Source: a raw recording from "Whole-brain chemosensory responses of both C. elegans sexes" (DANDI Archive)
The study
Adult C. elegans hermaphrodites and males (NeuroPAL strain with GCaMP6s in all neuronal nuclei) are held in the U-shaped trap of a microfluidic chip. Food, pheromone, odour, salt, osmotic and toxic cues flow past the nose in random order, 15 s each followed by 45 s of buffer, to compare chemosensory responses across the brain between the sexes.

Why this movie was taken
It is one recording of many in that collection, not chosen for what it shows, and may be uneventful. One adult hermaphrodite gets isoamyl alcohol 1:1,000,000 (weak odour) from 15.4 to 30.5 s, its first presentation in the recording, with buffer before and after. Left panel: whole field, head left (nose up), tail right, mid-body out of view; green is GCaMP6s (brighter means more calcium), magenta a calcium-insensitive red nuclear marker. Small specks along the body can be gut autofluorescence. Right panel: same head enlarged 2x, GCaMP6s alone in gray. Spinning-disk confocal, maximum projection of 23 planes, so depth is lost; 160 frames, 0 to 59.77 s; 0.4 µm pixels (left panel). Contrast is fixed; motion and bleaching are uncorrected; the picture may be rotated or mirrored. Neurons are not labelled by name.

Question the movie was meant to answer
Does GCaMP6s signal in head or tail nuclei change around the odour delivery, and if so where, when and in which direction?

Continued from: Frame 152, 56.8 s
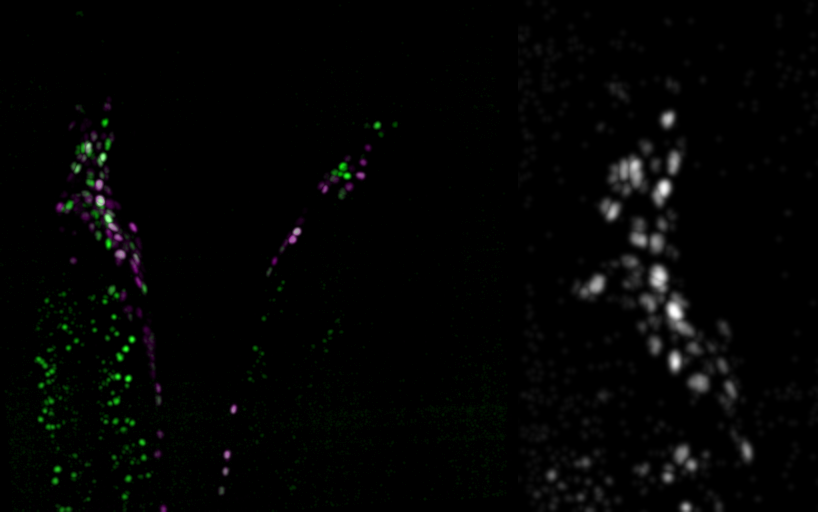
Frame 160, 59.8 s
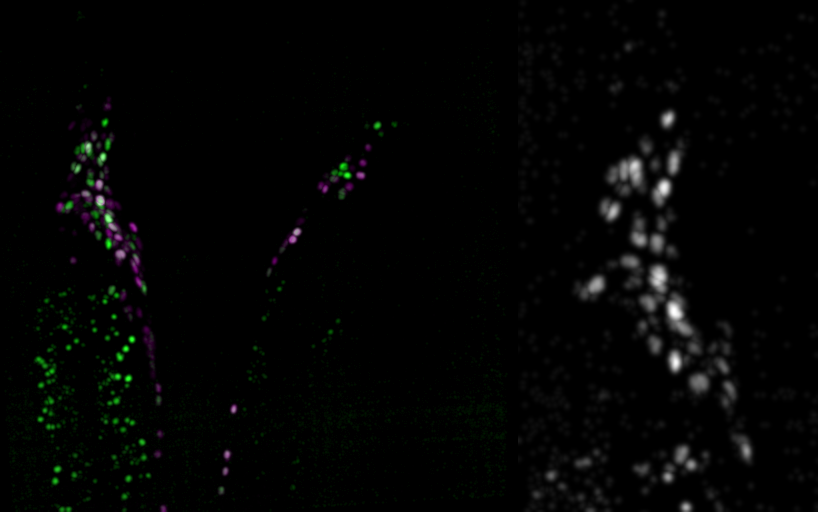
The nucleus beside the presumed nerve ring starts to gain calcium again, more than 26 s after scheduled odour removal. Between 56.8 and 59.8 s its marker-labelled signal rises about 2.7-fold and its GCaMP-labelled signal by nearly 60%. It does not rise alone: its neighbour beside the ring doubles, and the dimmer companion in the posterior group rises by almost 90%. The same trio rose before the network switched near the end of the odour.

Their return in buffer shows that odour is not required. They may form an early part of the cycle that carries the network towards its other state, and the opposing set has just begun to weaken slightly, but the movie ends before any switch. Movement is unlikely, because the head is stable and most neighbours do not change.

Over the whole minute, both head and cord move between two opposed states, with a few cells at the tail. No visible nucleus shows a convincing change tied to odour onset, and the switch near removal cannot be separated from spontaneous cycling. Repeated presentations, with named neurons, would be needed to find a weak sensory response.

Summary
In the amphid system, odour reaches ciliated endings at the nose, and sensory neurons pass signals through the nerve ring to interneurons and motor neurons. Other work shows that isoamyl alcohol lowers AWC calcium and its removal raises it (PMC8600271). The main event here is different: two opposed sets of neurons exchange activity three times, at about 7–12 s, 29–36 s and 44–49 s. Of the tracked nuclei, 19 belong to one set and 17 to the other, in the head, ventral cord and front of the tail. Most of the tail ganglia do not take part.

The switches appear in both labelled signals, and more strongly in the one labelled as the calcium-insensitive marker. That signal also jumps several-fold at odour onset and removal in another animal given strong odour, so the labels are probably exchanged, or the marker channel at least carries calcium. Head movement is a poor explanation: the head drifts by well under a micrometre without jumps at the switches, and neighbours change in opposite directions.

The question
Partly answered. Signals do change around the odour, but no change can be assigned to it. At onset (15.4 s) no more nuclei change than in quiet seconds without a cue, and the network keeps the state it entered before odour. A nucleus beside the presumed ring rises from about 20 s, some five seconds after onset, but it was also high at 0 s and rises again at about 57 s in buffer. Around scheduled removal (30.5 s) the network switches back, raising one set and lowering the other. The first falls begin at about 29 s, before removal, and similar switches occur before odour and long after it. Removal may have hastened that switch; one trial cannot tell. In a second animal given the same weak odour a network switch also began before removal, while a third showed very little switching. A small AWC-type fall or rebound in dim or overlapped nuclei remains possible.

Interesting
1. The two opposed sets behave like the forward and backward command states known from other whole-brain recordings, where AVA and RME are anticorrelated and long-lasting (PMC13661047). Confidence is high that the sets alternate, low on their identity. NeuroPAL identification of the close-pair, ring-side and cord nuclei, with AVA silencing, would test it.

2. The nucleus beside the presumed ring, its neighbour and a dimmer posterior companion rise before the switch at 29–36 s and together again from about 54 to 59.8 s. They may lead one phase of the cycle or help trigger it. Confidence is low to moderate, because only one full lead was recorded. Long buffer-only recordings, and activating these cells, would distinguish timing from cause.

3. Most of the brightest GCaMP-labelled nuclei hold nearly constant through all three switches. They probably contain much static fluorophore rather than tonic calcium, although a few are too close to the display limit to judge. Comparing the raw channels, or imaging a strain without GCaMP6s, would settle which signal reports calcium.

